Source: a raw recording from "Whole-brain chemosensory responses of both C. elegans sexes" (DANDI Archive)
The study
Adult C. elegans hermaphrodites and males (NeuroPAL strain with GCaMP6s in all neuronal nuclei) are held in a U-shaped microfluidic trap, with head and tail in one field of view. Food, pheromone, odour, salt, osmotic and toxic cues flow past the nose in random order, each for 15 s followed by 45 s of buffer, to compare chemosensory responses across the brain between the sexes.

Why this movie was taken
It is one recording of many in that collection, not chosen for what it shows: one adult hermaphrodite (20220427_h4) given 10 mM copper sulfate, a toxic cue, for the first time in its recording. Left panel: whole field, head on the right (nose up), tail on the left, mid-body out of view; green is GCaMP6s (brighter means more calcium), magenta a calcium-insensitive red marker of neuronal nuclei. Small specks along the body can be gut autofluorescence. Right panel: same head, 2x, GCaMP6s alone in gray. Left-panel pixels 0.4 µm. 160 frames, 0 to 59.77 s, about 0.38 s apart; copper 15.0 to 30.1 s, buffer before and after. Maximum projection of 23 planes, so nuclei at different depths can overlap; fixed contrast; motion and bleaching not corrected.

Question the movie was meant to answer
Does GCaMP6s signal in head or tail neuronal nuclei change around copper delivery or removal, and if so, where and when?

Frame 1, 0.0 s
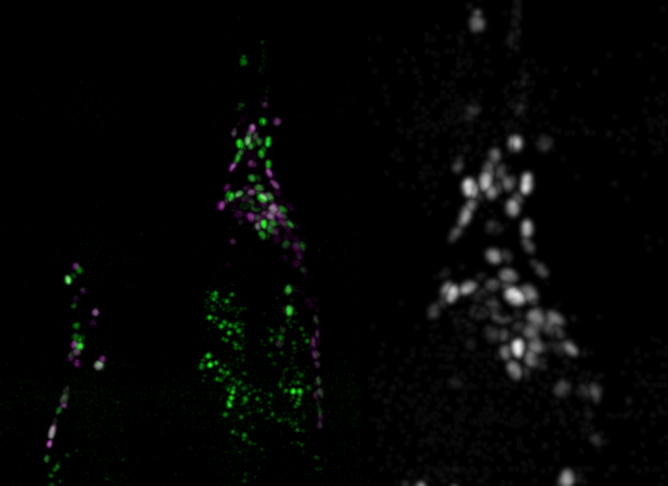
The worm's nervous system is in buffer, before its first copper pulse of this recording, and the frame gives its baseline. The head holds the anterior nuclei nearest the nose and, behind them, the denser ganglia around the nerve ring, the main neuropil where sensory, inter- and motor neurons connect. A string of marker-labelled nuclei running back along the body is probably the ventral nerve cord, and the tail ganglia form the separate cluster. The specks between them are probably gut granules, not neurons.

In other work, copper is detected by ciliated amphid neurons opening at the nose, notably ASH, with ADL and ASE contributing. Depolarisation lets calcium in, and their output drives command interneurons such as AVA toward backing away. Nuclear GCaMP6s follows that calcium with some lag. The copper will test which neurons respond to its arrival or removal, and whether the tail, outside the nose stream, is recruited through the circuit.

GCaMP6s is already uneven: several anterior nuclei and two in the posterior ganglia are bright, while many neighbours are dim. This fits ongoing activity, but indicator expression and overlapping depths also set brightness, so one frame cannot separate them. No nucleus can be named without the NeuroPAL colours.

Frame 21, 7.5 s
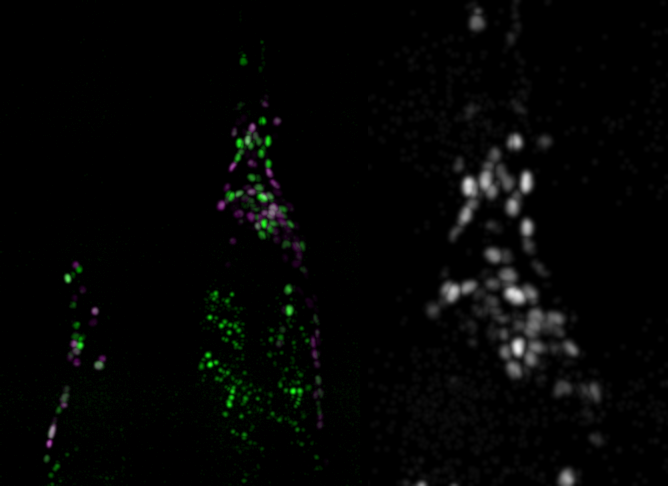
The nervous system stays near its baseline while only buffer passes the nose, and no nucleus shows an abrupt calcium rise. The bright anterior nuclei and the two brightest in the posterior head ganglia keep their rank throughout. Steady brightness over seven seconds favours sustained calcium or high indicator expression over brief transients in these cells.

The main drift is a gradual dimming in a few nuclei, clearest in a weak one on the flank between the anterior group and the nerve-ring ganglia, which loses more than a third of its signal. In the tail, most nuclei hold, but one of the most posterior also loses about a sixth. Calcium there may be slowly relaxing, perhaps as spontaneous circuit activity subsides. Bleaching is a poor explanation because bright neighbours hold, but the red marker dims in the tail nucleus too, even faster than GCaMP6s, so a shift in depth cannot be excluded.

The head hardly moves, so a sharp change after copper arrives should stand out, whereas a continued slow fall should not be credited to copper.

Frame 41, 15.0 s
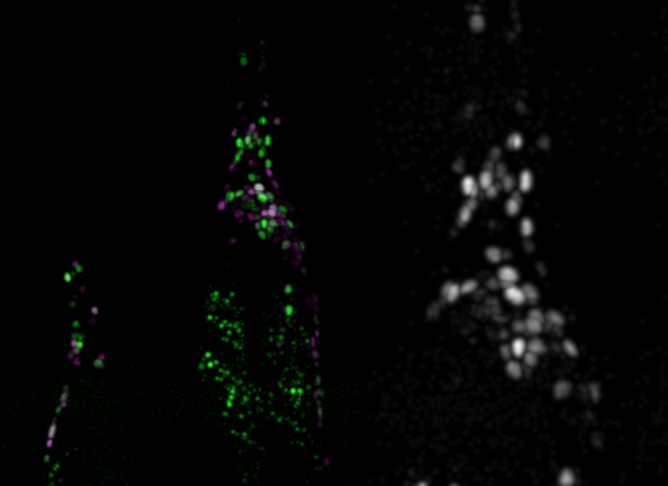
A neuron in the ganglia around the nerve ring has switched on just before copper. Its nucleus, immediately anterior to the brightest one there, starts to rise at about 13 s and has nearly doubled by 15.0 s, while the adjacent bright nucleus barely changes. A nucleus toward the ventral cord and one in the ganglion behind begin weaker rises. Two dim nuclei in that ganglion had been climbing since about 8 s, and one has gained well over half. Meanwhile one weak flank nucleus loses about 70% of its signal between 11 and 15 s.

Copper is only nominally switched on at 15.0 s, so this shift, with some cells rising as others fall, is probably spontaneous. It resembles the exchange between forward and reversal networks; AVA is known to change activity spontaneously in immobilised worms (PMC6158224). No cell here can be identified.

The red marker, supposedly blind to calcium, brightens in the same rising nuclei, roughly fourfold in the first cell, and fades in those that dim. A pure depth shift should scale both signals alike and disturb steady neighbours, so mixed or exchanged channels are more likely, and the marker is not a safe reference. In the tail, the posterior nucleus keeps dimming and nothing clearly rises.

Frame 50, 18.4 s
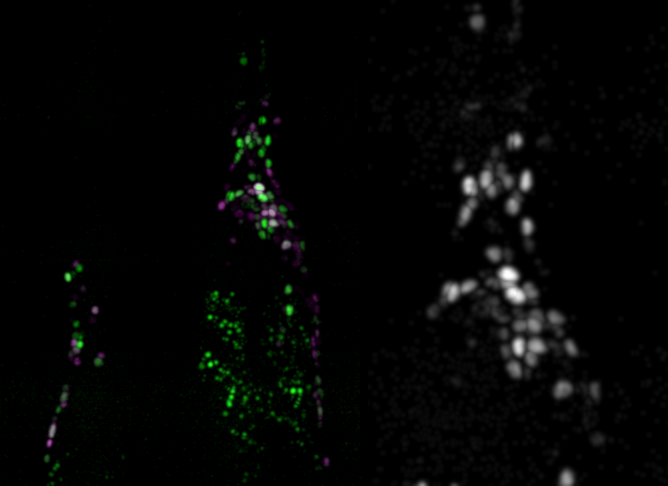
The active nerve-ring neuron keeps building calcium signal in the first 3.4 s of nominal copper, and a small group of neurons rises with it. Its nucleus exceeds its bright neighbour by about 16.5 s, then reaches a plateau close to the display ceiling, so this is a sustained state rather than a brief transient. The neighbour now brightens too, by about a seventh, though overlap may contribute. In the ganglion behind, the nucleus beside the steady bright one gains more than half, a dimmer one just anterior creeps up, and the nucleus toward the ventral cord rises by about two thirds.

This slow, shared ramp resembles the coordinated reversal-command activity (AVA and its partners) described in other whole-brain recordings. Copper sensed by ASH could be reinforcing it, but every one of these cells except the bright neighbour was already rising before the switch, so a spontaneous command state remains the simpler reading.

Most anterior nuclei hold steady, weak flank nuclei stay dim or fade, and the tail shows no clear rise; its posterior nucleus only continues its earlier dimming. The response is therefore selective, which argues against a general brightness change. The red marker still follows the recruited cells, so the two channels are not cleanly separated.

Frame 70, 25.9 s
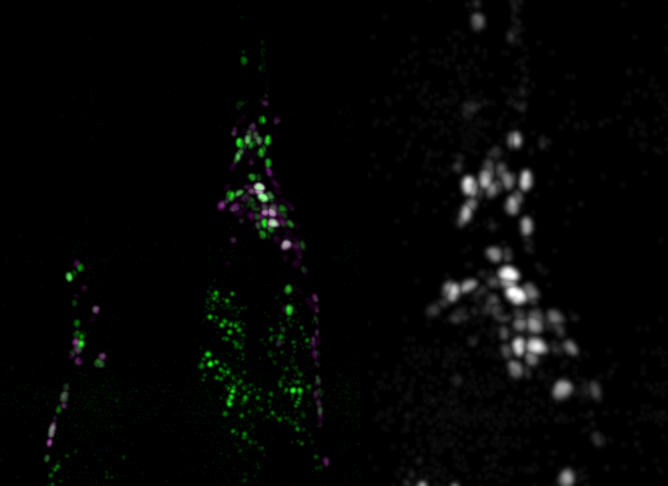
The recruited neurons hold or deepen their rise while copper is still flowing, so this is a sustained, slowly spreading state. The first nerve-ring neuron stays on a plateau. Its bright neighbour has now climbed to the display ceiling, by about a third over baseline, and was thus recruited as well; further increase in either could be hidden. In the ganglion behind, the ramping nucleus matches its steady bright neighbour by about 22 s and then passes it, while the dimmer one just anterior levels off. The nucleus toward the ventral cord also brightens, to more than three times its baseline.

Recruitment now reaches further. From about 21 s a previously almost invisible nucleus on the opposite flank of the nerve-ring ganglia appears weakly, and two anterior nuclei begin to brighten, by about a fifth to a quarter. Staggered ramps over seconds fit recurrent interneuron and motor-neuron activity, probably a reversal-like state, better than a single fast sensory response. Copper may be sustaining it, but the early onset still leaves its trigger uncertain.

The weak flank nuclei near the anterior group remain dim, the other anterior nuclei are steady, and the tail shows no clear rise.

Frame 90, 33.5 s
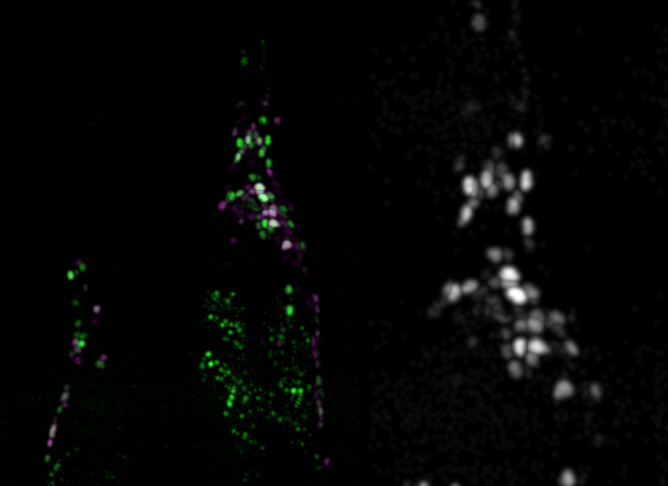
The recruited circuit outlasts the copper: calcium signal stays high through the nominal switch to buffer at 30.1 s. A slight decline has begun, and in the ramped nucleus of the ganglion behind and the one toward the ventral cord it starts before the switch, so it need not reflect removal. The first nerve-ring neuron softens only a little, and its neighbour stays at the display ceiling.

The closest thing to an off-response is in the faint, late-recruited nucleus on the opposite flank, which holds through copper and loses most of its signal between about 31 and 33 s. A cell following the cue with a delay would look like this, but the head shifts slightly at about 32.7 s, and one trial cannot decide. Behind it, a separate small nucleus just begins to emerge. The spot nearest the nose steps down at the switch, but it carries no marker, so a nudge from the flow is likelier than a neuronal response.

The anterior group is not silent: three of its nuclei brighten steadily across the switch, by about a fifth, so the state is still spreading while the first cells relax. No nucleus switches on abruptly at removal, and the tail shows no clear response.

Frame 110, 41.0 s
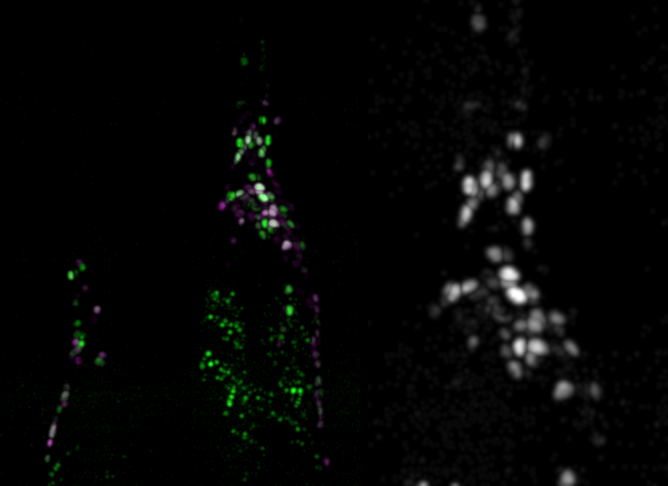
The reversal-like state is now relaxing slowly, about 11 s after copper was nominally replaced by buffer. The ramped nucleus in the ganglion behind the nerve ring, the one toward the ventral cord and the first nerve-ring neuron each lose a similar small amount, under a tenth of their signal, and the ganglion nucleus slips below its steady bright neighbour. Because that neighbour holds, as do the dimmer nuclei just anterior, bleaching alone is a poor explanation; falling calcium as recurrent drive weakens is more likely.

Other cells gain against this decline. A small isolated nucleus on the opposite flank of the ganglia more than doubles. It lies about 6 µm behind the faint nucleus that was lit during copper, so it is a different cell. Several anterior nuclei also brighten, by roughly a tenth. These slow rises began around or before removal and develop over many seconds, which looks more like a circuit-state shift or spontaneous activity than a prompt response to removal. The marker rises in the same cells, so some depth change cannot be ruled out.

The tail shows no clear rise.

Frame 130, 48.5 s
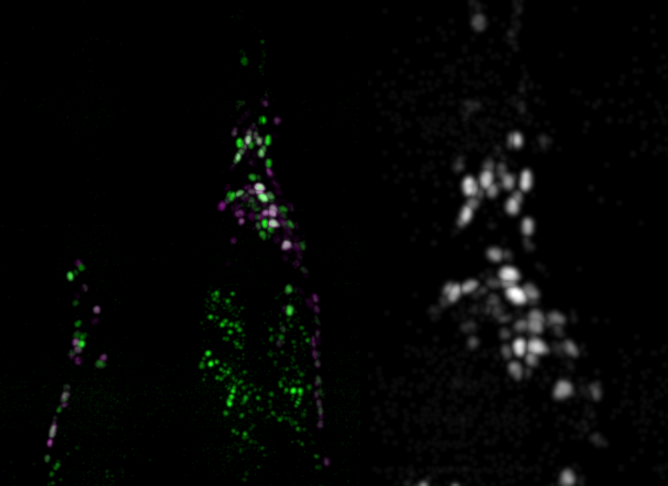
The recruited circuit continues its slow return toward baseline, still incomplete about 18 s after nominal copper removal. The first nerve-ring neuron loses a little more signal and now sits more clearly below its near-saturated neighbour, yet remains among the brightest cells. The formerly ramping nucleus in the ganglion behind it stays below its steady partner, and the two dimmer nuclei just anterior now decline as well, while the nucleus toward the ventral cord holds. Calcium extrusion and weakening recurrent drive probably both contribute; for changes this small, bleaching cannot be excluded.

The isolated nucleus on the opposite flank reaches a plateau, and a very faint nucleus just anterior to it becomes discernible by the end. This may be weak spontaneous activity or a small depth shift, and its lateness argues against a direct response to copper removal.

No neuron switches on sharply. The anterior nuclei that had brightened stay raised, with one still gaining slightly, and the tail ganglia show no clear response, so evidence for a distinct off-response remains weak.

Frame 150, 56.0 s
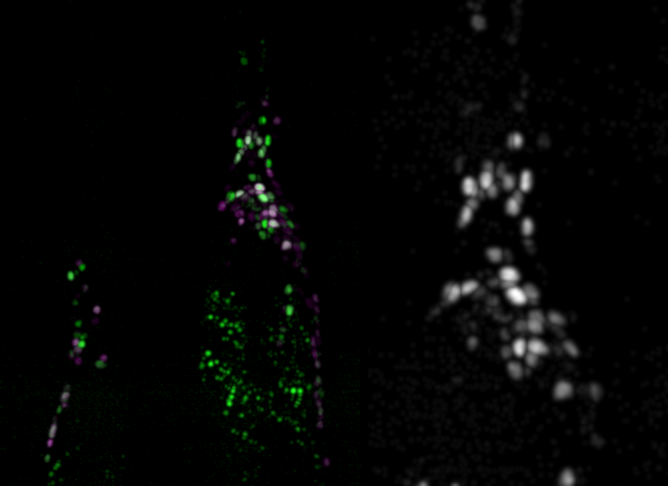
The recruited circuit keeps winding down slowly between 18 and 26 s after nominal copper removal. The first nerve-ring neuron stays bright below its near-saturated neighbour, the formerly ramping nucleus in the ganglion behind drifts further below its steady partner, and the nucleus toward the ventral cord loses about a tenth. Calcium signal lingering this long fits a persistent command-like state better than simple passive decay after a 15 s cue.

The main new event is on the opposite flank of the nerve-ring ganglia. The inner of a pair of bright nuclei there, level until about 51 s, brightens by about a third by 56.0 s while its outer partner does not. The red marker rises in it too, so overlap or depth may contribute, but its timing, about 20 s after removal, makes a direct response to the switch unlikely. The isolated nucleus behind it also gains slightly, and the very faint one between them dims. A dim nucleus beside the ventral-cord one stays within its usual fluctuation.

No sharp off-response appears in the head, and the tail ganglia remain without a clear rise. Copper's causal role is still unproven, because the first rise preceded its delivery.

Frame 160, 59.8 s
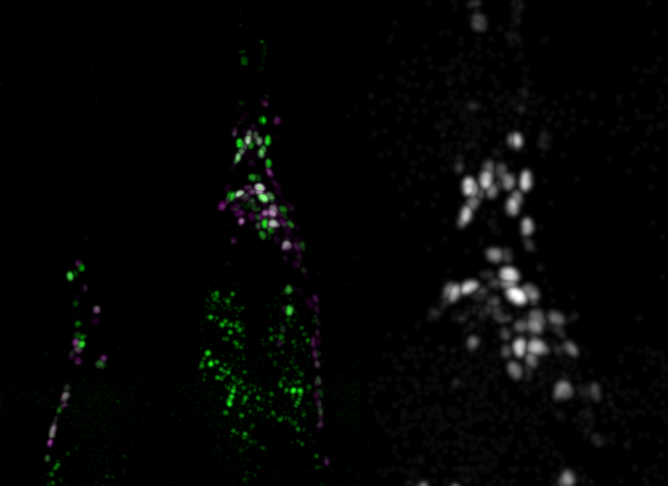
The recruited neurons end the recording still well above baseline, almost 30 s after nominal copper removal, while one late neuron is still gaining. The first nerve-ring neuron, the once-ramping nucleus in the ganglion behind and the one toward the ventral cord each keep roughly 60% of their peak rise. The inner nucleus of the bright pair on the opposite flank keeps climbing, now clearly above its outer partner, and the isolated nucleus behind it strengthens too, so the network is not at rest.

Across the movie, a few head neurons rise around copper onset, several anterior nuclei join during and after copper, and weak flank nuclei fall, with slow partial relaxation, no sharp off-response and no clear tail rise. Persistent interneuron activity would fit this, but a reversal-command state remains a guess without cell identities. Because the first changes came before the switch, this trial gives no clear evidence that copper caused them, and because the red marker changes in the same cells, it cannot serve as a calcium-free reference. Repeated pulses, named cells and cleanly separated channels would be needed.

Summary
In other work, amphid sensory neurons such as ASH detect copper at the nose and drive command interneurons and motor neurons toward backing away; nuclear GCaMP6s reports the resulting calcium with a lag. Here, the network changed state before copper. Two dim neurons in the ganglion behind the nerve ring climbed from about 8 s, weak flank neurons faded (one by about 70% between 11 and 15 s), and a nerve-ring neuron switched on from about 13 s. During copper (15.0 to 30.1 s) that neuron tripled its baseline signal, its bright neighbour rose by about a third to the display ceiling, and one neuron in the ganglion behind and one toward the ventral cord roughly tripled. A faint opposite-flank neuron was lit from about 21 s until just after removal. Three or four anterior neurons rose slowly from about 20 s onward. The recruited cells relaxed slowly and kept about 60% of their rise at 59.8 s, while a second opposite-flank neuron rose from about 32 s and a lateral nerve-ring neuron from about 51 s. This probably reflects recurrent interneuron and motor-neuron drive, possibly a reversal-like command state, but no cell is identified.

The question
The movie answers partly. GCaMP6s does change around copper delivery: the 15.0, 18.4 and 25.9 s frames show the rises in the nerve-ring neuron, one neuron in the ganglion behind it and the neuron toward the ventral cord. All three began about 2 s before nominal onset, so copper probably did not start them. Immobilised worms show such changes spontaneously (PMC6158224), and in another hermaphrodite given copper a comparable group switched on about 7 s before delivery. At removal there is no sharp off-response; the nearest candidate is the faint opposite-flank neuron, which fades between about 31 and 33 s. The tail shows no clear rise tied to either switch; one posterior tail nucleus loses about half its signal, starting before copper. A further limit is that the red marker rises and falls in the same nuclei, often by more than GCaMP6s, here and in the other recordings compared. It is not a calcium-free reference as shown; mixed or exchanged channels are likely, and depth shifts may add to it.

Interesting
1. The recruited neurons stay active almost 30 s after copper ends. This could be a self-sustaining circuit state or slow nuclear calcium clearance. I am fairly sure of the persistence, unsure of its cause. Naming the cells by NeuroPAL, repeating pulses and inhibiting candidates such as AVA after removal would test it.

2. Weak flank nuclei fade as the nerve-ring neuron switches on. Opposing circuits, such as forward and reversal networks, could be exchanging activity. I am fairly sure of the timing, less of the cause, since the marker fades with them and depth shifts could contribute; bleaching is unlikely, because neighbours hold. Checking the raw channels for mixing and repeating buffer-only recordings would test it. Dividing by the red marker would not help while it follows activity.

3. Late risers appear after copper: an opposite-flank neuron from about 32 s and a lateral nerve-ring neuron from about 51 s, which gains about half by 59.8 s. This could be delayed recovery signalling or spontaneous activity. I am fairly sure of both rises, unsure of their meaning. Varying copper duration would show whether their timing follows removal.

